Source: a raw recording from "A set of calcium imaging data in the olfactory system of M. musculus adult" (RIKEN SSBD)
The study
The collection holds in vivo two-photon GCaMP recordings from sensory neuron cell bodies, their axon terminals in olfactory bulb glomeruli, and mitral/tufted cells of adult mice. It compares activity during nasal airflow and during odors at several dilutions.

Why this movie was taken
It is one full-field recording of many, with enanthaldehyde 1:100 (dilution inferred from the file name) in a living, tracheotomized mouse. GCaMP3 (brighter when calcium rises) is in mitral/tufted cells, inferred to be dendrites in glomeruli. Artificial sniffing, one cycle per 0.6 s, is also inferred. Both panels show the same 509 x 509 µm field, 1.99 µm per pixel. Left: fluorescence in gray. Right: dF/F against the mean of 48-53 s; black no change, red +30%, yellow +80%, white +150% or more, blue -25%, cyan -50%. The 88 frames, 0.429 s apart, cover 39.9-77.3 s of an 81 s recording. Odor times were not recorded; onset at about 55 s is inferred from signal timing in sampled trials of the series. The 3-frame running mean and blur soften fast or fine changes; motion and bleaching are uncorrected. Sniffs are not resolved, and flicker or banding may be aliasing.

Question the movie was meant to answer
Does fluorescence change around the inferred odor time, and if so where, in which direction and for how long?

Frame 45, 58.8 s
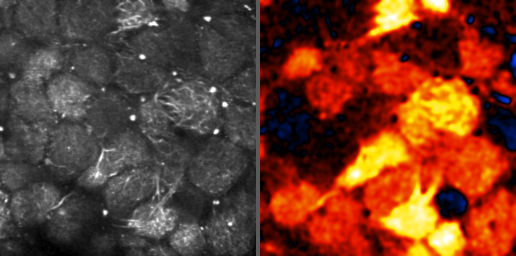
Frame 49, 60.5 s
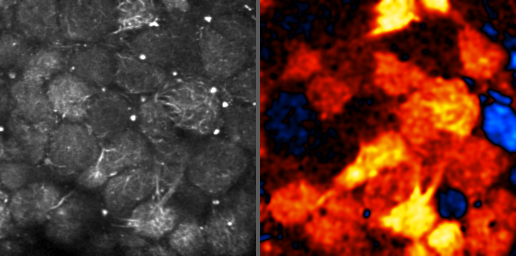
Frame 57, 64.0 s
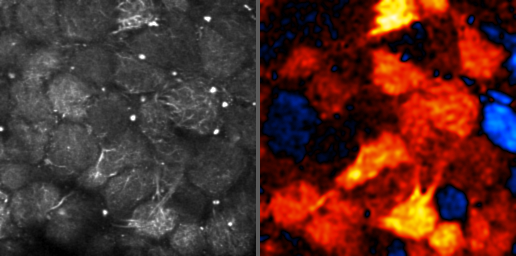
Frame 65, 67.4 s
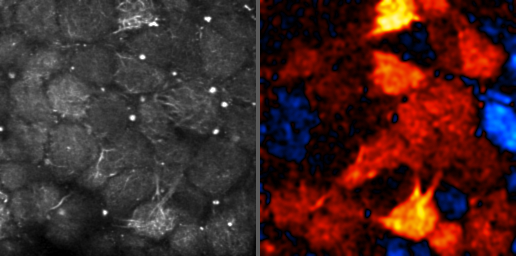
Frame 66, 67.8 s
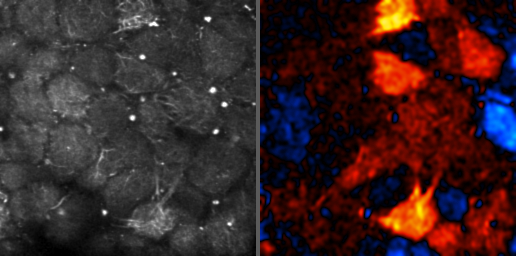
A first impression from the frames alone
A glomerulus switches from odor excitation to a deep, flat suppression that does not recover after the main response collapses. Seen: its tufts rise to about 40%, cross reference near 58.8 s, reach about 25% below it by 60.5 s and stay near 30% low to 77.3 s. The level hardly changes while the large neighbour fades, while other glomeruli collapse at 67-68 s, or while delayed excitation appears. Known: suppression this deep needs calcium to have been raised at rest. Inference: the flat level may be a floor, with resting or airflow-driven activity fully silenced and then held off by a slow process such as GABA-B signalling, loss of receptor-axon input or slow intrinsic hyperpolarization. The change of sign without any recovery is the unusual part. The notes say the suppression repeats in two other trials at differing depths, which weakens a strict floor.

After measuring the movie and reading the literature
Odor briefly excites, then silences, one glomerulus
In one mouse, one odor briefly excited a single olfactory-bulb glomerulus and then pushed it, in three of three trials, down to nearly the same low level, where its probable sniffing rhythm was almost undetectable until the recording ended.

Missing tests first. No recording without airflow was available, the sniff times are unknown, and inhibition was not blocked. Whether the low level is true silence, and what causes it, is therefore untested. Everything below concerns one glomerulus, one odor and three trials.

The observation is real. The mitral/tufted tuft at the right edge brightens by 49%, falls below reference at 58.8 s and sits 38% low at 70-77.5 s. It does so in 3 of 3 trials. The tissue moves by less than a pixel, border landmarks stay sharp while dendritic texture fades, and a static glomerulus stays constant. The running mean and the dF/F display cannot have produced it, because raw gray values show it.

The reader thought that differing depths weaken a floor. In absolute terms, baselines spread by 21% (0.169, 0.200, 0.210) but late levels by only 3% (0.130, 0.133, 0.130), also in five alternative sub-regions. With three trials this is suggestive, not proof. It is not a rule either: of four other dimming regions only one at the bottom edge does the same, and one diverges.

Before odor the glomerulus shows a 0.66 Hz ripple, the alias expected for one sniff per 0.6 s. Late in the recording 5-8% of it is left, while four other glomeruli keep 89% or more in all trials. Airflow had not stopped, although one left glomerulus lost a third or more of its ripple. The peak is clean in trials 1 and 3 but not in trial 2, and the sniff identity is inferred. Late ripple is low but within the range of equally dim regions, as expected if nothing is left to detect.

The plateau is not perfectly flat. It steps down with shared haze at 67-68 s. Subtracting half of the haze removes the step; subtracting more makes the plateau rise slightly, so slow partial recovery is possible. If file numbers give trial order, the state resets before the next trial.

Best reading: near-complete loss of detectable ongoing activity (0.7). The main rival is partial suppression below GCaMP3 sensitivity. Slow inhibition, intrinsic hyperpolarization and lost receptor input all remain possible; others found suppressed mitral/tufted calcium nearly always with reduced glutamate (PMC8059884), the nearest paper I opened. Raised, airflow-driven resting calcium with a uniform inactive level is known (PMC13116878). What I did not find in print is an odor taking a glomerulus from excitation to a baseline-independent level with loss of its ripple. The likely source paper could not be opened and may plot this recording, so this is a new case of a known kind.

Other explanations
1. Motion, focus or edge artefact, about 2%: subpixel shifts, sharp landmarks, unregistered data give the same ripple result.
2. Bleaching, gain or vascular dimming, about 1%: static glomerulus constant, dimming bounded by the glomerulus.
3. Partial suppression below GCaMP3 sensitivity, about 25%: fits the common level and ripple loss equally well; not separable here.
4. Airflow stopped: against, four glomeruli keep the ripple in 3/3 trials; for partial weakening, left_supp falls to 0.54-0.73.
5. Ripple is not sniffing but slower activity or tracheal breathing aliasing: open, since sniff cycle is inferred and trial 2 has a comparable off-frequency component. The common level does not depend on this.
6. Causes. Reduced or adapted receptor input: published support only. Lateral inhibition: for, many neighbours active; against, the plateau outlasts their collapse, needing a slow process such as GABA-B. Intrinsic hyperpolarization: for, follows excitation; against, stronger responders end near -10%, and small_dark is suppressed with little or no prior excitation.
7. Carry-over between trials: not supported if file numbers give acquisition order (unknown), as baseline rises from trial 1 to 3.

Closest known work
PMC8059884 (opened, passages read), nearest: same, biphasic excitation and suppression in single glomeruli (3.5% of pairs, as glutamate), and suppressed M/T calcium nearly always with reduced glutamate; differs, 2-4 s odors, scored to 0.5 s after offset, no common-level or rhythm test in passages read. What is left as new: convergence on one level from different baselines, with ripple loss, lasting after the main response.
PMC13116878 (opened, passages read): same, raised resting calcium, partly airflow-driven, brought by TTX to a uniform inactive level, allowing graded decreases to odor; differs, mixed cell types, awake, floor not produced by odor.
PMC6597857 (opened, passages read): suppression of M/T cells, detection depends on baseline; single inhalations.
PMC11908152 (opened, passages read): suppressed M/T glomeruli in awake mice; no within-trial sign change to a floor in passages read.
PMC4219419 (opened, passages read): 15 s odors, tufted adaptation; no deep lasting undershoot in passages read.
PMC3578271 (opened, passages read): calcium falls in juxtaglomerular cells firing at rest; different cells.
PMC3610170 (opened, passages read): M/T odor dynamics, awake versus anesthetized; no lasting suppression in passages read.
PMC4585128 (opened, no text match): abstract attributes habituation to reduced receptor input.

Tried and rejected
Drift, focus, bleaching, gain: rejected (above). Shot noise as the source of the ripple: brighter static g(75,150) shows only 0.1-0.9. Averaging and display: the 3-frame running mean cuts a 0.66 Hz signal to 19%, lowering ripple before and after odor alike, so it cannot create the difference; it blurs onset and crossing by about 1 s. dF/F against 48-53 s cannot create it, since raw gray shows it and 40-44 s agrees with 48-53 s within about 2%. The excerpt ends at 77.3 s, so 'does not recover' is limited to that. Undisclosed offset, haze and 8-bit compression affect absolute percentages; one optical plane only.
Generality tested and NOT supported as a rule: of three other late- or transiently-dimmed regions and left_supp, only bottom-edge botC also converges (baseline spread 20%, late 3%), and it has almost no pre-odor ripple; small_dark converges partly (22% to 9%) and rebounds; upRcorner diverges (3% to 9%); left_supp barely changes (10% to 6%). Uniqueness also rejected, since botC dims 20-36% late after excitation. Field-wide ripple loss tracks dimming in ripple-rich blocks (rho 0.71-0.86), but blocks are not independent.

